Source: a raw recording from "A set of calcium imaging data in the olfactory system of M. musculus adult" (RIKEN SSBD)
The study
In vivo two-photon GCaMP imaging in adult mice of sensory neuron cell bodies, their axon terminals in olfactory bulb glomeruli, and mitral/tufted cells, comparing activity during nasal airflow and during odors.

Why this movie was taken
It is one trial (field anterior2, trial 1, rate 300, probably mL/min) of a series repeating airflow at rates including 50, 100, 200 and 300 over the same field. It was not chosen for what it shows and may be uneventful. It films olfactory sensory neuron axon terminals in glomeruli of the olfactory bulb; GCaMP variant and genotype are not recorded. Both panels show the same 509 x 509 µm field (1.99 µm per pixel). Left, gray: fluorescence, lightly smoothed. Right: dF/F against the mean of 0-9 s, 4 µm blur: black no change, red +12%, yellow +32%, white +60% or more, blue -10%, cyan -20%. 104 frames, 0.429 s apart, 3-frame running mean, 0.0 to 44.2 s. Stimulus times are not recorded; onset near 13 s is inferred from signals in sampled trials, and its end is unknown. There is no breathing trace and no motion or bleaching correction. Sniffs cannot be resolved; fast flicker or banding may be aliasing.

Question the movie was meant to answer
Does fluorescence in the axon terminals change during nasal airflow without a named odor, and if so where and when?

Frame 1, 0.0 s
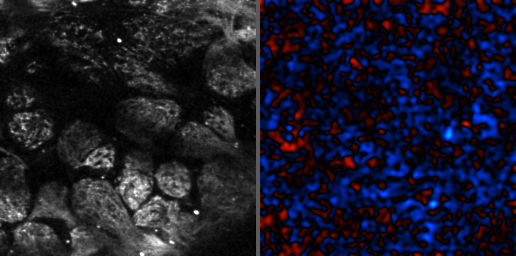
The axon terminals of olfactory sensory neurons are near rest here, with no glomerulus clearly active as a unit. They fill rounded glomeruli, many about 60-120 µm across, while looser speckled and fibrous areas are probably incoming axons of the olfactory nerve layer or glomeruli grazed by the focal plane. The dark gaps probably hold unlabelled periglomerular cells, glia and vessels.

From other work, axons converging on one glomerulus generally share one odorant receptor, so each glomerulus acts as one input channel. Receptor activation in the nose raises cAMP, opens cation and chloride channels and drives spikes; calcium then enters the terminals, triggers glutamate release onto mitral, tufted and periglomerular cells, and brightens GCaMP. Many sensory neurons also respond to mechanical force through the same cAMP pathway, so airflow alone could excite them, as could trace odorants in the air. The trial tests whether flow recruits particular glomeruli, and when.

Resting brightness differs among glomeruli, but that may reflect indicator level, axon density or focus as much as calcium. The change map is a fine mosaic of weak rises and falls that mostly ignores glomerular borders. A faint crescent of increase along one glomerulus's edge, with decreases inside it, looks more like noise or slight tissue movement than shared input.

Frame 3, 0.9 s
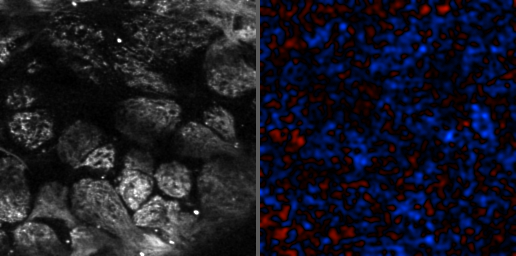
The sensory axon terminals stay near rest, and no glomerulus switches on. The glomeruli keep the same outlines and brightness, and most of the small rises and falls rearrange without respecting glomerular borders, as expected from noise rather than shared receptor input.

One small glomerulus, the upper of the adjoining pair below the large one at the field's edge, is a possible exception: a weak decrease lasts throughout and by now roughly matches its outline. Its terminals may hold slightly less calcium than their average over the first 9 s, perhaps because spontaneous or breathing-linked input rises later in that period. A slight shift in focus is just as plausible, since a small rise sits beside it in the gap, and the running mean makes neighbouring frames share data, so persistence over 0.9 s is weak evidence.

The earlier crescent of increase has shrunk to patches, which further weakens any reading of it as glomerular activity.

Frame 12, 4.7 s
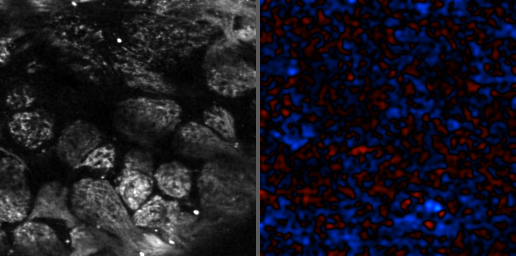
The sensory axon terminals remain in baseline, with small transient fluctuations but no lasting glomerular response. The small glomerulus flagged earlier loses its outline-matching decrease by about 2.6 s, so there is little reason to read it as a sustained low-calcium state. Just across the border, a patch along its lower neighbour's upper edge rises by about 3% near 2-3.5 s and then fades. Spontaneous firing in a few axons could do this, but input shared by that receptor's axons should spread through more of the glomerulus.

The lacy glomerulus toward the opposite side and the small cluster of terminals above it both go from weak increases to weak decreases of 2-4% by 4.7 s. Their calcium may fluctuate with breathing, although slight focus change would also move them together. In the lower field a brief band of increase of about 2% crosses several glomeruli and gaps near 3.4 s. Because it runs along the scan lines and the terminals shift sideways by no more than about 0.1 µm in this period, a momentary brightness or focus change during those lines, perhaps breathing-linked, is likelier than shared input or sideways tissue movement.

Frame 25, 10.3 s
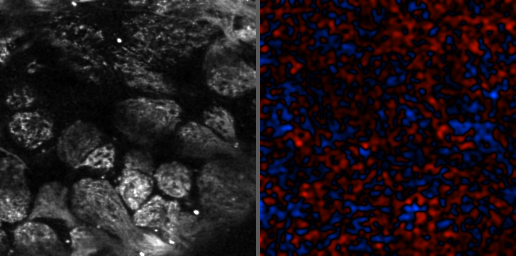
The sensory axon terminals remain at baseline, and no glomerulus shows a sustained rise as a unit before the inferred airflow onset near 13 s. The lower glomerular cluster swings from about -4% at 4.7 s to +3% by 6.4 s, then loses most of this by 7.7 s. Another slight rise near 9.4 s crosses borders and gaps, and gives way to mixed signs by 10.3 s. Breathing-linked input could fluctuate like this, but axons sharing a receptor should brighten within their own glomerulus, so noise or small focus changes are likelier.

The lacy glomerulus supports that reading: its decrease weakens, then a rise along its lower edge near 8.6 s continues into neighbouring tissue, and by 10.3 s edge rises sit beside decreases. In the adjoining pair, the lower glomerulus's upper border, which rose earlier, now falls while its inner end rises. These reversals stay within a few percent and occur with no measurable sideways shift of the terminals, so they give little support either to spontaneous firing of that receptor's axons or to tissue sliding; detection noise is enough to explain them.

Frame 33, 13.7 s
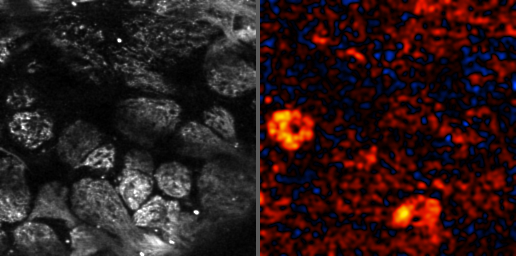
The sensory axon terminals now show their first clear glomerular responses. Two well-separated glomeruli brighten by 13.7 s, near the inferred airflow onset. One end of the lower cluster's lowest glomerulus rises first, at 13.3 s, then the rise reaches most of its terminals, at about 13% on average. The lacy glomerulus still has mixed signs at 13.3 s but brightens nearly throughout, by roughly 10-25%, one frame later. The lag may not be biological, because the running mean blurs onset and a line scan could catch the lower glomerulus later in the same frame.

Unlike the earlier fluctuations, these rises fill the glomeruli and largely spare close neighbours, so shared receptor input is far likelier than movement. Spikes are probably opening presynaptic calcium channels in each receptor's axons, through flow-evoked force or trace odorants. The lacy glomerulus's weakly responding core is probably a gap in its axon mesh holding unlabelled dendrites. Terminals at the field's upper edge begin to rise too, by about 6%, and the small bright glomerulus between the two responders by about 5%, not yet convincingly.

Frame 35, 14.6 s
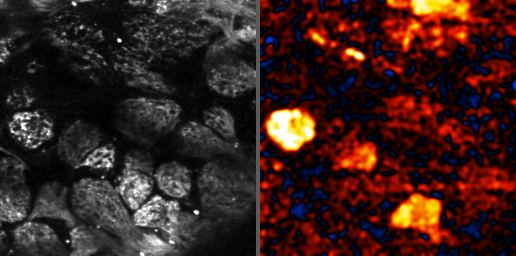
The airflow-period response is growing and recruiting more receptor channels. In the lacy glomerulus, terminals climb from about 10-25% to 40-60%, with about a third of the area at the display ceiling, within 0.9 s, while the lower cluster's responder fills in at roughly 20-30%. Continued spiking probably adds calcium faster than terminals clear it, with slow GCaMP kinetics and the running mean stretching the climb. The lacy core now rises too, though less; it may hold sparse axons or collect light from around it.

The small bright glomerulus between them now rises throughout its outline, by about 17%, making its response convincing. Terminals at the field's upper edge brighten to about 27%, with patchier rises in the fibrous tissue beside them. Two short streaks farther along that tissue are probably active axon bundles, or edges of glomeruli grazed by the focal plane.

Several other glomeruli, including the large central one and the broad, dim one opposite the lacy glomerulus, rise weakly by about 4-6%, above their baseline scatter. Drive is therefore graded across receptor channels rather than confined to a few, and the strong responses are the receptor-specific extreme.

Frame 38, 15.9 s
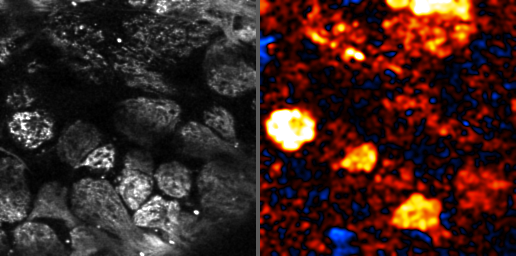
The responding terminals hold their calcium high, but the receptor channels follow different time courses. The lacy glomerulus reaches its peak by about 15.9 s, with more than half of its area at the 60% display ceiling and its core lower. The lower cluster's responder levels off near 25-33%, as if calcium entry and clearance are roughly balanced. The small bright glomerulus is still climbing, to about 27%. Axons carrying different receptors probably differ in drive or adaptation.

Recruitment also spreads: terminals at the upper edge and the adjoining fibrous tissue brighten further, and the broad, dim glomerulus opposite the lacy one rises by about 7% as a unit. The large central glomerulus becomes patchier but stays about 5% up, a weak response that is already easing.

A compact decrease begins in a glomerulus at the lower edge near 15.4 s, about 2 s after the first rises, and reaches about -5% by 15.9 s; another begins alongside it among terminals at the field's edge above the lacy glomerulus. Airflow may be suppressing tonic input there through the receptors themselves. GABA-B inhibition of sensory terminals appears to act largely within the same glomerulus [PMC7335155], so an effect imported from active neighbours is less likely; local focus change remains possible.

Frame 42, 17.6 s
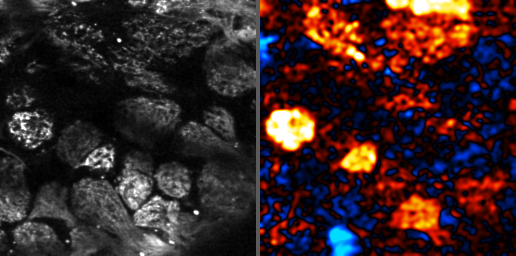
The receptor channels now separate further: the lower cluster's responder falls from about 28% to 19%, while the lacy glomerulus and upper-edge terminals stay strongly active. The balance inferred earlier was therefore brief. The lacy rise itself has lost about a tenth of its peak in the raw fluorescence, a decline the display ceiling partly hides. The small bright glomerulus keeps climbing slowly, to about 31%. The declining axons may be adapting, or their release sites may be under stronger presynaptic inhibition; the flow need not have stopped, since other channels persist.

The lower-edge glomerulus keeps losing signal, steadily deepening to about -18%, with a third of its area at the display's -20% floor. The terminals at the field's edge above the lacy glomerulus fall in parallel to about -11%. Two separated, compact and progressive losses strengthen the case for suppressed tonic input, with calcium being cleared after firing falls, though focus change could still mimic them.

The broad, dim glomerulus weakens and breaks into patches. Shallow decreases also spread over the dimly labelled tissue above it and the large glomerulus near the upper corner; because they cross borders, slight focus drift or blood-flow changes are likelier than receptor-specific inhibition.

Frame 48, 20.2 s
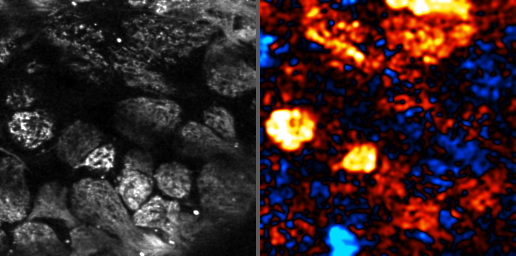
The receptor channels keep diverging: the lower cluster's responder declines steadily from about 19% to 10%, while the small bright glomerulus strengthens to about 38%. Opposite trends in two glomeruli this close argue against a shared focus or blood-flow change. The declining axons are probably adapting or under stronger presynaptic inhibition, while the other receptor's axons still receive sustained drive.

The lacy glomerulus and upper-edge terminals remain strongly active, suggesting that stimulation continues, but both are past their peaks: the lacy rise is down to about three quarters of its peak and the upper-edge one to about nine tenths. Slow adaptation during maintained drive would do this. The lower-edge glomerulus sits at the display's -20% floor, so any further loss is hidden, and the terminals above the lacy glomerulus at the field's edge stay near -11 to -12%. Both fit lasting suppression of tonic input, although a lasting focus shift is not excluded.

Weak rises of about 5% persist in the broad, dim glomerulus and in the bright glomerulus beside the small one, above their baseline scatter, so both are probably weakly recruited. The decrease below the adjoining pair deepens until about 18.9 s, then breaks up, still ignoring borders.

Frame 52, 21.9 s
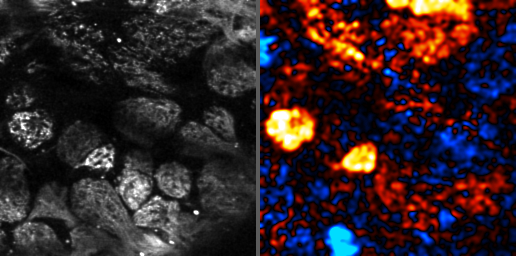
The responding channels remain active, but the strongest continue to ease. The lacy glomerulus's rise falls to about two thirds of its peak, with its core lowest and only about a seventh of its area still at the display ceiling. The upper-edge terminals now decline as well, to about three quarters of their peak. Calcium entry there is slightly below clearance, as receptor adaptation or presynaptic inhibition would produce. The small bright glomerulus holds near 36%, so the flow has probably not stopped.

The lower cluster's responder keeps falling and breaks into patches averaging about 4%, having lost most of its peak while its neighbour's drive persists. That supports channel-specific decline. The broad, dim glomerulus keeps a weak rise of about 4-5%, turning patchier, so it probably still receives slight drive.

The lower-edge glomerulus stays at the -20% floor and the terminals at the field's edge above the lacy glomerulus deepen to about -14%, with no sign of recovering tonic input. The decrease below the adjoining pair re-forms rather than disappearing, but still ignores glomerular borders, which fits focus or blood-flow change better than inhibition.

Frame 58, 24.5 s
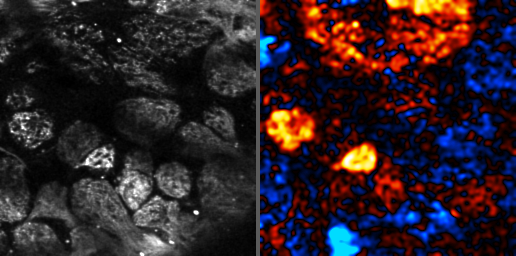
Drive is now collapsing in several receptor channels at once. The lacy glomerulus holds steady to about 23.6 s, then its terminals fall to about 15-30% by 24.5 s, so clearance outpaces calcium entry. Upper-edge terminals also drop, to about half their peak, though rises still fill the fibrous tissue below them. The lower cluster's responder passes through baseline near 23.5 s and averages about -4% by 24.5 s, about 11 s after it began. In three repeats of the same flow the lacy glomerulus and this responder shut down at this same moment, so the flow probably stops near 24 s.

The small bright glomerulus reaches its peak of about 40% near 23.2-23.6 s and then eases only slightly, which argues against bleaching. The glomerulus beside it keeps a rise of about 5%, while the broad, dim one fades to about 2%.

The lower-edge decrease persists at the display floor. In the large glomerulus near the upper corner, the shallow decrease, about -4%, now roughly follows its outline, so weak suppression there deserves more weight than I gave it, though focus drift remains possible. A similar loss appears in the large glomerulus below the lacy one at the field's edge.

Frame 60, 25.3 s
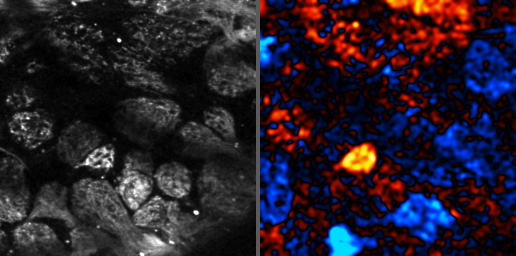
Calcium entry is now shutting down across several receptor channels. Lacy-glomerulus terminals fall from roughly 15-30% to broken patches averaging about 5% within 0.9 s, so clearance is nearly unopposed. Upper-edge terminals drop from about 25% to 15%, their fibrous tissue weakens with them, and the broad, dim glomerulus loses its rise. This common timing fits the end of the flow. The small bright glomerulus falls in step too, from about 36% to 28%, but keeps most of its rise, so its axons have both a flow-linked drive and another that outlasts it.

The lower cluster's responder sinks further below baseline, to about -10% over most of its outline. After strong firing, its axons may be less excitable or under presynaptic inhibition, leaving less tonic calcium than before. Slight movement could contribute, since a small rise persists at its edge.

Other glomeruli lose signal as the drive ends: the upper-corner glomerulus and the large one below the lacy glomerulus at the field's edge each fall to about -5%, following their outlines, which favours reduced tonic input over drift. The lower-edge glomerulus remains at the -20% floor, and the terminals above the lacy glomerulus at the field's edge near -13%. Neither shows recovery of tonic input.

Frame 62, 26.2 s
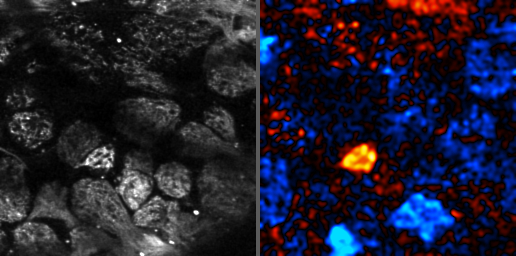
Drive to the airflow-responsive channels keeps fading, with no new recruitment. The lacy glomerulus loses its remaining rise, leaving a few spots among near-baseline terminals, so its axons have probably almost stopped adding calcium. The upper-edge terminals fall in step, from about 15% to 10%, and the fibrous tissue below breaks into noise-like patches. The small bright glomerulus also slips, to about 25%, but remains clearly raised, so its axons either keep firing or clear calcium more slowly.

The lower cluster's responder sinks slightly further, to about -12%, within a clear glomerular outline. That favours true loss of tonic calcium over movement, though a small rise persists at its edge. The lower-edge glomerulus becomes less uniform and may have begun to recover, but the change is close to flicker; the terminals above the lacy glomerulus at the field's edge have not changed.

A shallow decrease of about -3% also develops in the large central glomerulus and reaches neighbouring tissue, while the upper-corner glomerulus and the one below the lacy glomerulus hold near -5 to -6%. In repeats of this flow the central glomerulus also dips within its outline after the drive ends, so a mild loss of tonic input is plausible there, with focus or blood-flow change on top.

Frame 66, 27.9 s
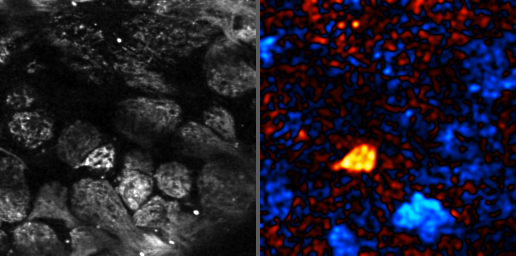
The airflow-evoked state is unwinding, but each channel does so in its own way. The lower-edge glomerulus recovers steadily from about -20% to -9%, and the terminals above the lacy glomerulus at the field's edge follow from about -14% to -10%, so the recovery I called close to flicker now looks real. As upper-edge terminals fade to near noise and the lacy glomerulus stays near baseline, tonic input is probably being released from suppression, starting about 2 s after the excited channels collapsed, as the end of the flow would allow.

The lower cluster's responder instead deepens to about -15%, nearer -20% in places. Opposite trends in these neighbours argue against shared movement and suggest a lasting after-effect of firing, such as reduced axon excitability or presynaptic inhibition.

The small bright glomerulus regains signal, from about 25% to 29%, and the rise now extends along its tapered end, perhaps into incoming axons. A rebound cannot come from slow calcium clearance, so its axons probably still fire, driven by a lingering odorant or by receptor activity that outlasts the flow. Shallow decreases in the central glomerulus break up, ending its brief dip.

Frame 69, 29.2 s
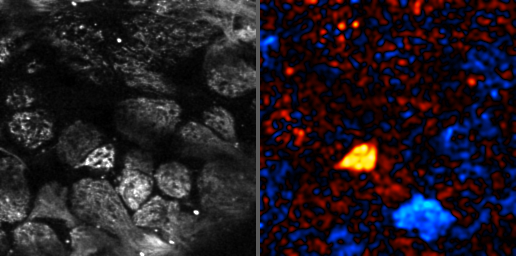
The receptor channels are mostly back near baseline, leaving one still driven and one still clearly depressed. The small bright glomerulus rises further to about 32-34% throughout its outline, about 4 s after the lacy and upper-edge terminals faded. Its axons therefore probably still fire, through residual odorant or receptor activity that persists without flow.

The lower-edge glomerulus continues to recover, its decrease shrinking from about -9% to -5%, and the terminals above the lacy glomerulus at the field's edge reach about -5% with it. This parallel return strengthens the case that tonic input was suppressed at both and is coming back. The lower cluster's responder stays near -13%, becoming more even and filling its outline, with the deepest parts easing slightly. Reduced axon excitability or presynaptic inhibition could outlast the drive this way, but the indicator cannot separate them.

The upper-corner glomerulus's decrease thins to about -2% and breaks up, as returning input or reversing focus drift would produce. Weak rises in the bright glomerulus just above the depressed one, and patches at the lacy one, remain too close to noise to call new recruitment.

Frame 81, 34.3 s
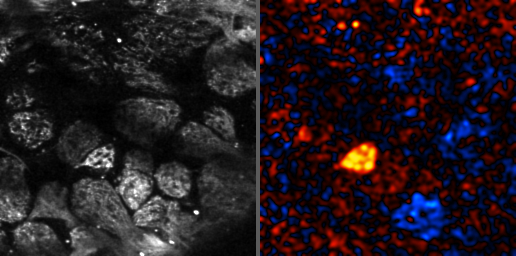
The lower cluster's former responder is slowly regaining its resting calcium. Its decrease eases from about -13% at 29.2 s to roughly -6% by 34.3 s, when near-baseline holes break up its outline. Tonic firing is probably returning about 10 s after the glomerulus fell below baseline. In other work, presynaptic inhibition after a brief input mostly fades within a second or so, so slow recovery of the sensory neurons' own excitability looks somewhat likelier unless inhibition is being renewed.

The lower-edge glomerulus is already near baseline by 30.0 s, completing its recovery, and ends 2-4% above it; the terminals above the lacy glomerulus at the field's edge reach baseline by about 31.7 s, and the upper-corner decrease breaks up by 32.6 s. The small bright glomerulus falls from about 33% to 24-27% and then holds, with its tapered end less active, so its axons probably keep firing well after the other channels have quieted.

Decreases around the adjoining pair wax and wane across borders, and a weak rise spans neighbouring glomeruli and gaps beside the bright one; both fit drift or noise better than shared input.

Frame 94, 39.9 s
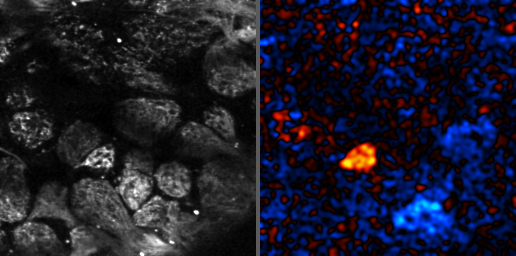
The lower cluster's former responder is losing resting calcium again, so its recovery was only partial. Its decrease fills back in from about 36 s and deepens from roughly -6% to -10% by 39.9 s, about 15 s after it first fell below baseline. Renewed presynaptic inhibition or a long-lasting drop in these axons' excitability could do this. Weak decreases of 1-2% also become commoner across the field, so focus drift or a blood-flow change probably adds to it, and a small rise just outside its upper edge suggests some movement.

The small bright glomerulus eases slowly from about 27% to 20%, still filling its outline. Its axons probably still fire but at a falling rate, whether through adaptation or fading residual stimulus.

A shallow decrease persists over the adjoining pair, mainly the lower glomerulus, but spreads over its borders by 39.9 s, leaving suppression uncertain. Patchy rises at the lacy glomerulus stay local, so its shared drive has not returned.

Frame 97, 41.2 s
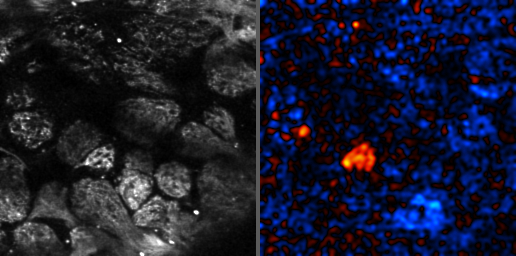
Sensory drive to the last active channel is fading faster. The small bright glomerulus falls from about 20% to 14% in 1.3 s, fairly evenly across its outline, so calcium entry into these axons is dropping below clearance. Adaptation or a dwindling residual stimulus could both do this. The field as a whole falls by less than 1% in the same time, so a general loss of signal explains little of it.

The lower cluster's former responder moves slightly back toward rest: its decrease eases from about -11% to -9% and opens around a near-baseline middle, with one patch still near -20%. Opposite-signed responses shrinking together argue against a field-wide loss of signal. But this glomerulus has eased and deepened before, so its recovery is uncertain.

The decrease over the adjoining pair stays near -4 to -5% but patchy, filling neither outline, which gives little support for suppression there. A shallow one returns along the upper-corner glomerulus's lower edge, probably through focus drift. The lacy glomerulus keeps one small rise beside weak decreases, suggesting slight movement rather than shared drive.

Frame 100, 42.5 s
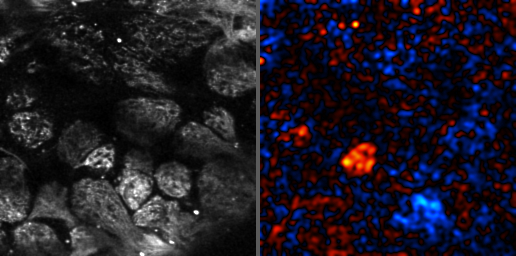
The small bright glomerulus is still driven: its terminals stop falling and hold near 14% throughout their outline. Calcium entry and clearance are roughly balanced again at this lower level. Its axons probably still fire weakly.

The lower cluster's former responder shows no clear recovery of its own. Its near-baseline middle closes by 42.1 s and the decrease averages about -7 to -8%, reaching about -20% near its upper edge; the slight easing since 41.2 s is little more than the rest of the field shows. Lasting low excitability or renewed presynaptic inhibition remains plausible. This depression persists while weak decreases elsewhere give way to mixed signs, so field-wide signal loss is a poor explanation. Because the wider decreases reverse, bleaching is an unlikely cause of them; focus drift or blood-flow change fits better.

Weak rises strengthen across the lower field from 42.1 s, but cross glomerular borders and gaps, more like slight focus change than new input. The lacy glomerulus's rise stays confined to one side, without shared drive.

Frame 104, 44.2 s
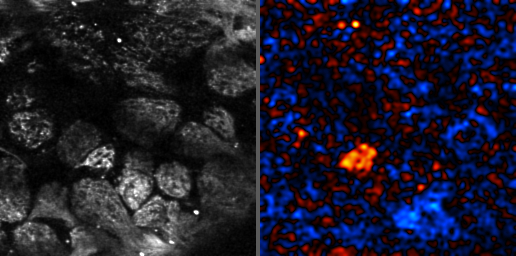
The small bright glomerulus regains a little calcium, its rise strengthening from about 14% to 17% across its outline by the end, a change only slightly above its baseline scatter. Its axons therefore probably still fire, about 30 s after the inferred airflow onset; a fluctuating residual stimulus or breathing-linked input could cause the partial rebound, so their decline need not be steady.

The lower cluster's former responder stays near -8%. Its deepest part near the upper edge eases while its opposite end deepens, so the depression persists to the movie's end. A spot of increase just beyond its border and weak decreases replacing the lower field's rises suggest slight tissue or focus movement on top. Around the adjoining pair, the decrease forms a curved band rather than filling either glomerulus, which also fits movement.

The lacy glomerulus shrinks to one small rise. Overall, airflow-period responses were receptor-channel specific, with different durations and after-effects, though force and trace odorants cannot be separated here.

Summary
Olfactory sensory axons sharing a receptor generally converge on one glomerulus, where spikes let calcium into their terminals, drive transmitter release and brighten GCaMP. Until about 13 s the terminals showed only border-crossing fluctuations. From 13.3-13.7 s, the lacy glomerulus and the lower cluster's responder rose. By 14.6 s a third of the lacy one was at the 60% display ceiling, the small bright glomerulus and upper-edge terminals had joined, and several others, including the central and the broad, dim glomerulus, had risen by 4-6%.

The channels then diverged. The lower cluster's responder peaked near 28% at 15.4-15.9 s, passed baseline near 23.5 s and stayed below it to the end. The lacy glomerulus peaked at 15.9 s and slowly lost about a third of its rise; it and the upper-edge terminals then collapsed around 24-25 s, with the lacy one at baseline by 26 s and the upper edge by 28 s. The lower-edge glomerulus decreased from 15.4 s, sat at the -20% display floor from about 19 s and recovered by 30 s; terminals at the field's edge above the lacy glomerulus did the same more weakly. The small bright glomerulus climbed to about 40% near 23 s, dipped to 25% as the others shut down, rebounded to about 33%, and was still up 17% at 44.2 s. Receptor drive, adaptation and presynaptic inhibition probably shape these differences.

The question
Partly answered. Axon-terminal fluorescence clearly changes in particular glomeruli, near the inferred airflow onset. The quiet map at 0.0 s against 14.6 s shows onset in the lacy glomerulus, the lower cluster's responder, the small bright glomerulus and the upper-edge terminals. The 24.5 s frame shows fading activity, broad recruitment in the upper fibrous tissue and the lower-edge decrease. The 29.2 and 44.2 s frames show one persistent rise and one lasting decrease.

Three repeats at this rate recruit the same glomeruli at 13-14 s and shut down at the same 24 s, so flow probably lasted about 10-11 s; single trials at lower rates (200 and 50) show mostly smaller responses. This ties the changes to the stimulus, but flow timing is unrecorded, there is no no-flow control, and trace odorants could contribute. Terminals shift sideways by no more than about 0.4 µm, so sideways movement explains little; focus change is harder to exclude for the decreases.

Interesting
1. The lower cluster's responder goes from excitation to depression lasting about 20 s. The decrease also covers an adjoining strip, up to about 25 µm wide, that was hardly excited; part of it was already falling by 17-18 s, so it probably holds separate, suppressed axons. In repeats the responder itself stays well up until 24 s and its after-depression is shallower, so the early fade varies between trials. Reduced excitability or renewed presynaptic inhibition could explain it. Confidence is moderate; test with motion-corrected repeats and GABA-B and D2 receptor blockers.

2. The lower-edge glomerulus loses signal while others are excited, and recovers only after they fade. It does so in every repeat, and less at lower flow, as do the terminals above the lacy glomerulus. Airflow probably suppresses tonic input, most simply through the receptors, since GABA-B inhibition of sensory terminals is reported to be largely within one glomerulus [PMC7335155]. Confidence is moderate, because flow-locked focus shift could mimic it. Image its sensory neuron cell bodies, apply the blockers and track focus with a calcium-insensitive label.

3. The small bright glomerulus stays active long after the lacy one quiets. Its dip near 24-26 s and rebound by 29 s suggest one flow-linked drive and one that outlasts the flow. Its receptor may detect a lingering trace odorant, or stay active after flow ends. Confidence is high for persistence, low for cause. Compare filtered with unfiltered air, vary flow rate and duration, and record flow and breathing.

